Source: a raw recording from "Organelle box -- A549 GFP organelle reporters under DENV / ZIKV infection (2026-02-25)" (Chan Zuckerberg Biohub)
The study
Live A549 human lung adenocarcinoma cells, each well carrying one GFP-tagged organelle marker, were imaged in 3D every 6 h on a spinning-disk confocal in two uninfected wells, a Dengue-virus well and a Zika-virus well. The collection allows organelle and cell appearance to be compared across conditions over time.

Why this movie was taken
It is one uninfected control field from well A1, one of 18 control fields with this marker; nobody chose it for what it shows. Left, grey: GFP-tagged EDC4, a marker for P-bodies, as the archive's maximum projection, which may not span the cells' whole depth. Right, grey: label-free phase reconstructed from brightfield, one plane. There are 4 frames, at 0, 6, 12 and 18 h after the first; 0.352 µm per pixel. No virus was added to this well. Fluorescence is reduced in size, with fixed contrast and gamma 0.7, and the brightest parts can saturate. Bleaching, drift and focus are uncorrected. Cells can move, divide or detach unseen between frames. Fields of one well may overlap and are not independent replicates.

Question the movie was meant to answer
Without virus, how do the EDC4 signal, its distribution within cells, and the cells' shape, number and arrangement compare across the four time points?

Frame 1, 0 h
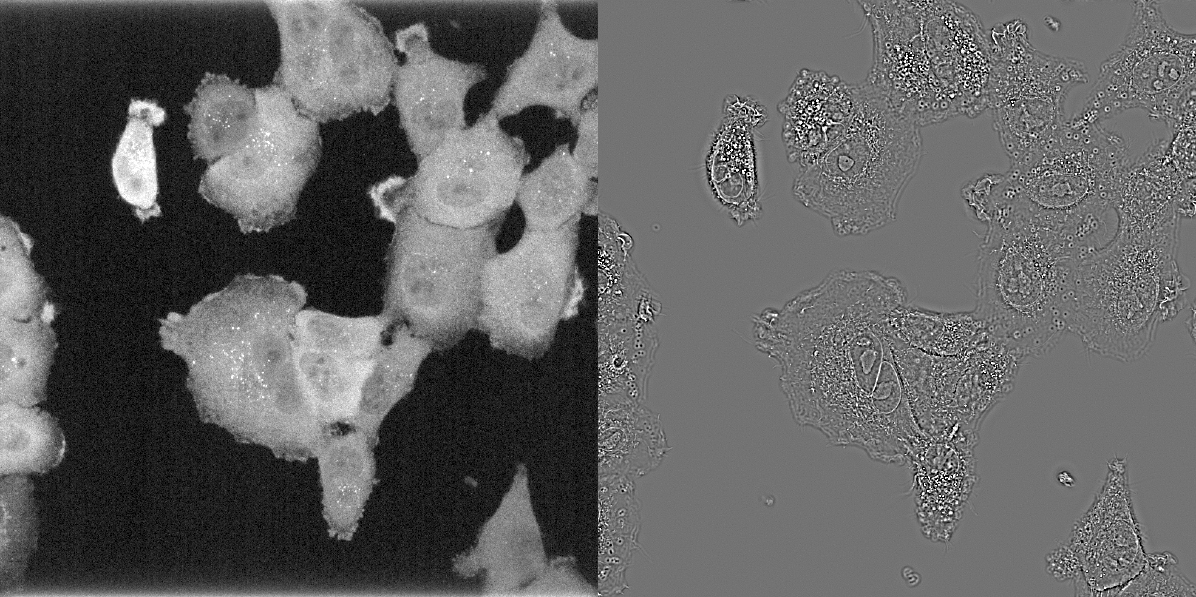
These A549 lung carcinoma cells are growing attached in loose islands that cover just under half the field, and their EDC4 is split between a large diffuse cytoplasmic pool and a few condensed P-bodies. In other work, EDC4 acts as a scaffold bringing together the decapping enzyme DCP2, its partner DCP1 and the exonuclease XRN1 (PMC8984151). P-bodies are membraneless condensates in which these proteins gather with translationally repressed mRNA. They exchange molecules with the cytosol, so their number and size tend to follow the supply of untranslated mRNA, stress and the cell cycle. With no virus here, the series shows how much EDC4 and cell behaviour vary by themselves, the baseline for the Dengue and Zika wells.

At 0 h, the broadly spread cell in the lower island holds dozens of small puncta, mostly gathered beside its two adjoining nuclei. Both cells of the upper pair and the lowest cell of the lower island hold smaller clusters, several cells of the right-hand group have a few bright ones, and others show almost none. Nuclei are dimmer than cytoplasm, with darker spots that are probably nucleoli, consistent with a mainly cytoplasmic protein. The smaller cell of the upper pair is packed with phase-visible vesicles. Most cells are flat with ruffled free edges, suggesting active, adherent cells with room to spread. One isolated, narrow cell, apparently with two nuclei, is much brighter and partly saturated. It may express more tagged protein or be contracted and more concentrated; one frame cannot separate these.

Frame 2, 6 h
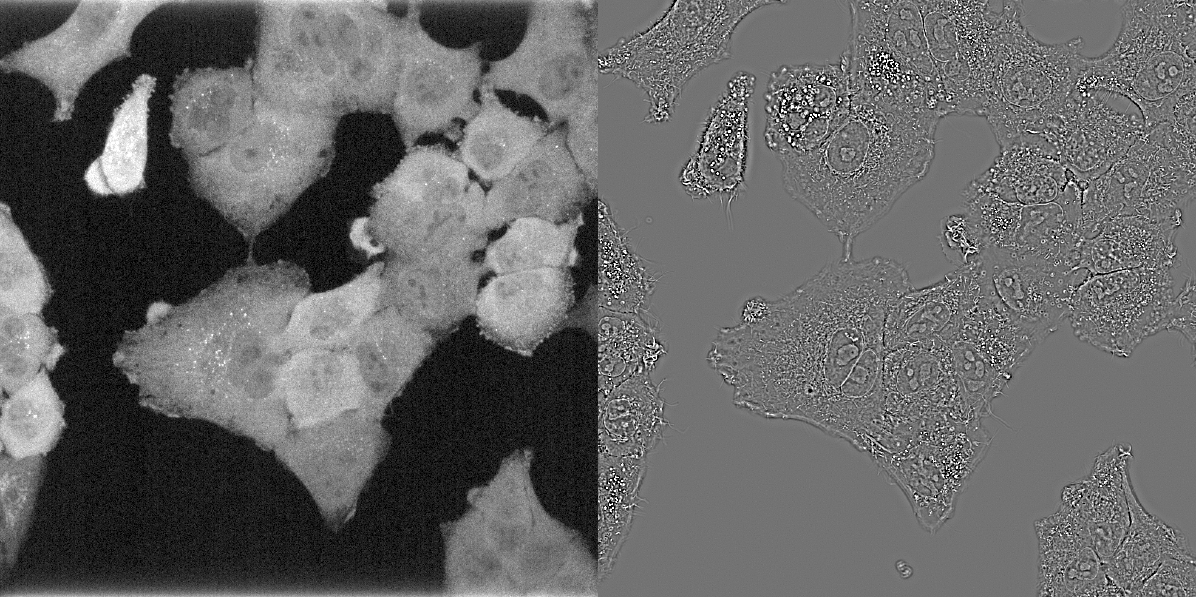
Part of the condensed EDC4 has been lost or dispersed, so bright P-bodies are sparser across the field while the cells keep spreading and joining. The density of bright puncta, judged against each cell's own diffuse signal, is roughly half that at 0 h, whereas diffuse EDC4 dims only slightly. The lowest cell of the lower island has spread and lost nearly all of its cluster without dividing, and the bright puncta of the right-hand group have largely gone. A fall in untranslated mRNA as the cells settle could dissolve P-bodies in this way, but an uncontrolled shift in focus or projected depth could also hide some.

The broad cell and both cells of the upper pair still carry puncta beside their nuclei. Individual bodies cannot be followed across this gap, so what persists is each of these cells' tendency to condense EDC4, and it is not shared by all the cells that began with puncta.

The larger cell of the upper pair has drawn its free side into a taper ending in a thin strand that reaches the broad cell, probably a protrusion making contact or a retraction fibre left from one. The lower island has broadened and now joins the right-hand group more extensively. At that group's outer edge, two bright, compact cells with few puncta lie where one larger punctate cell lay, so it has probably divided. In other work, P-bodies dissolve at mitosis and daughters hold fewer than the mother (PMC3534667), though no mitosis was caught here. The isolated narrow cell remains bright, with a separate-looking lobe at its base that could be a fold or a second cell.

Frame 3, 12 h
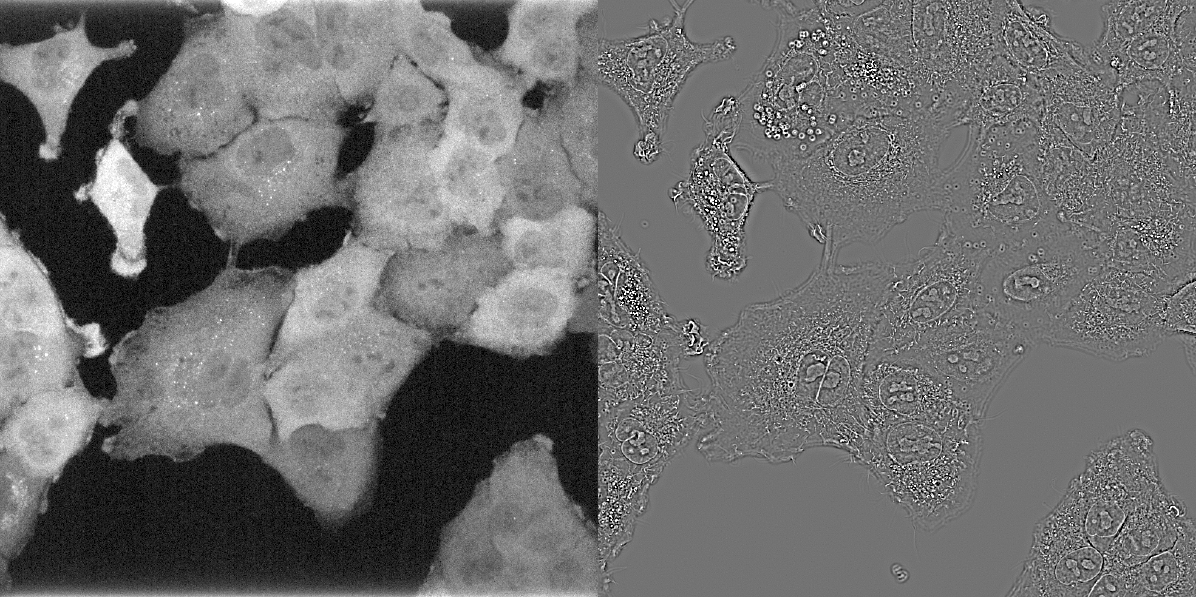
The cells keep closing gaps by spreading and making contacts, while the broad cell and the upper pair stay the clearest P-body-bearing cells in a field where bright puncta continue to thin out. The lowest cell of the lower island still has almost none, so its loss of P-bodies was not momentary. The larger cell of the upper pair has lost its taper and rounded out, meeting the right-hand group. A short tether still joins it to the broad cell, which now also touches the left-hand cells. A contact that persists through this reshaping fits an adhesive bridge, though what holds it is not visible.

The broad cell's puncta are more scattered around its nuclear region, whereas those of its upper neighbour line up beside the nucleus. P-bodies are known to interact with microtubules (PMC3534667), so shape change may redistribute them, but rebuilding would look the same. Its two adjoining nuclei, still without an EDC4 boundary between them, suggest the broad cell is binucleate.

The isolated bright cell is now diamond-shaped with several processes, one reaching the upper pair, so it is still remodelling rather than simply collapsing. Two nuclear outlines and no separate lobe suggest one binucleate cell. The upper pair's other cell has flattened to roughly twice its earlier area, so the phase-visible vesicles that crowded it are now resolved as separate rings around its nuclear region. They may be vacuoles or lipid droplets and have not clearly enlarged; such vesicle-rich cells therefore occur without virus.

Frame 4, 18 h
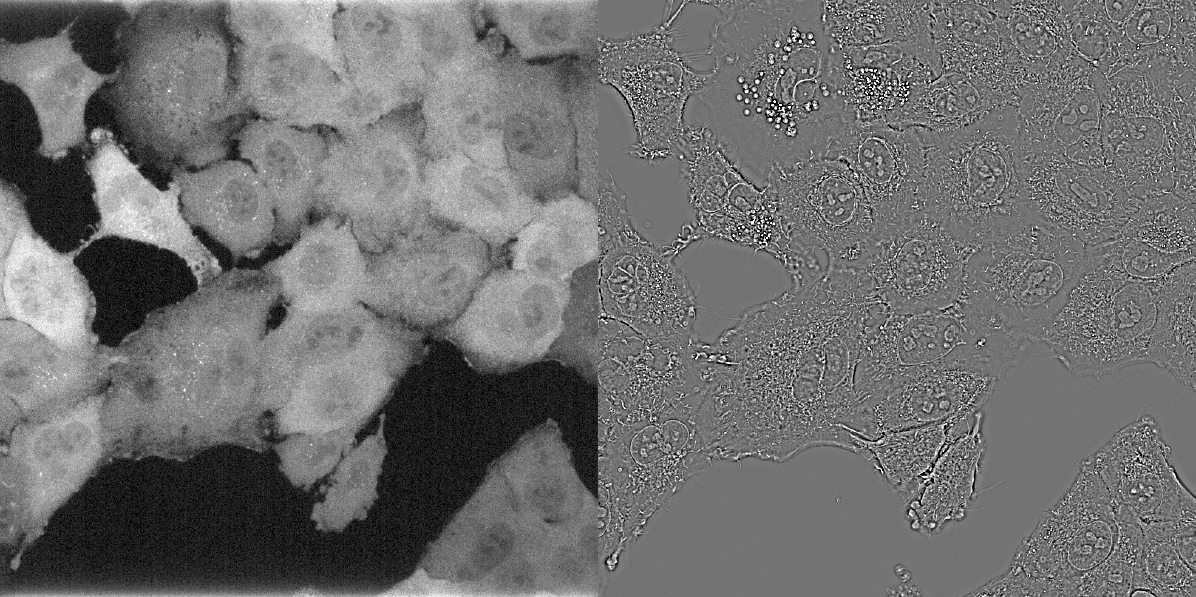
Two cells have probably divided unseen, while neighbouring cells kept spreading and closing gaps until about three quarters of the field is covered. Where the larger cell of the upper pair lay, two smaller cells now adjoin, each with one nucleus and mostly finer, dispersed puncta; together they cover nearly the area of the cell they replace. In other work, P-bodies dissolve at mitosis and re-form as daughters separate, without keeping the mother's number (PMC3534667), so these may be rebuilt bodies in daughters, though neighbours moving in cannot be excluded. The lowest cell of the lower island has likewise given way to two narrow, compact cells, either daughters still respreading or contracting cells.

The broad cell did not visibly divide and keeps its scattered puncta, so P-bodies remain visible in it at all four time points. Fewer of them are bright, but its diffuse EDC4 has dimmed too and its strongest puncta stand out from the cytoplasm about as well as before. Elsewhere bright puncta have become sparser again.

The isolated bright cell has widened and now bridges the left-hand group and the broad cell. Its footprint has nearly doubled since 0 h, yet it remains far brighter than most cells, which favours more tagged protein as a main cause of its brightness. Its modest dimming could come from flattening or bleaching. The vesicle-rich cell has spread thin, its vesicles clustered around what look like two nuclei, and it remains attached.

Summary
EDC4 helps bring mRNA decapping and decay enzymes together. In other work, it moves between the cytosol and P-bodies, which are condensates of these proteins with untranslated mRNA. Here most tagged EDC4 stays diffuse in the cytoplasm throughout, with a minority in puncta whose number differs strongly between neighbours. Bright puncta are most frequent at 0 h and become sparser, most steeply by 6 h, when the lowest cell of the lower island loses its cluster without dividing. The broad cell of the lower island still carries puncta at 18 h, although they scatter from beside the nuclei by 12 h.

Meanwhile the cells spread, remodel their edges and join. A thin strand links the upper pair to the broad cell at 6 h and remains as a short tether at 12 h, and by 18 h the islands are largely continuous. Three cells are each replaced by two smaller ones, one in the right-hand group by 6 h and two more by 18 h, probably through unseen division. The bright, narrow cell sprouts processes by 12 h and bridges neighbours at 18 h. These are mostly healthy-looking, adherent cells filling free space.

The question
The movie answers partly. All four frames show diffuse cytoplasmic EDC4 and dimmer nuclei, but the puncta do change. Their density, measured against local cytoplasm with noise subtracted, falls to about half by 6 h and about a quarter by 18 h. Mean diffuse signal falls only about a tenth. Bright puncta also thin out in three other uninfected fields, two of them in the second well, so this is probably a common baseline trend. Fewer untranslated mRNAs as cells settle, spread and divide could cause it; focus, projection depth, bleaching and the dilution of puncta over spreading cells could contribute.

Shape and arrangement change clearly: cells cover about 47% of the field at 0 h, then 57%, 69% and 77%. A by-eye count of nuclei rises from roughly 27 to roughly 40, through probable divisions and cells entering the field. Absolute P-body numbers, total EDC4 and division rate remain unmeasured, and 6 h gaps hide turnover. One field cannot represent the well.

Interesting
1. The broad, probably binucleate cell keeps P-bodies for 18 h while many neighbours lose theirs. Large size, extra genome copies or a long-lived translation state could sustain its condensates. The isolated bright cell also appears to have two nuclei but few clear puncta, so extra nuclei alone may not be enough. The persistence is fairly certain, the cause a guess. Counting P-bodies against cell volume, DNA content and protein synthesis across many cells would test this.

2. The two cells that replace the larger upper cell have mostly finer, dispersed puncta at 18 h, and the probable daughters in the right-hand group have few at 6 h. P-bodies may have dissolved at mitosis and be regrowing; other work finds fewer in daughters than in the mother (PMC3534667). Confidence is low, because no mitosis was seen, lineages are uncertain and puncta also decline in undivided cells. Imaging every few minutes with a cell-cycle reporter, at low light, would test it.

3. The upper pair's other cell holds conspicuous phase-visible vesicles from 0 h, which separate into distinct rings as it spreads thin from 12 h without clearly enlarging, and it keeps EDC4 puncta. They could be lipid droplets, vacuoles or lamellar-body-like organelles; A549 cells can store lipid and form multilamellar bodies in long culture (PMC5085087). The persistence is clear, the identity unknown. Neutral-lipid and lysosomal dyes, or electron microscopy, would distinguish these; the cause could matter when judging vacuoles in infected wells.

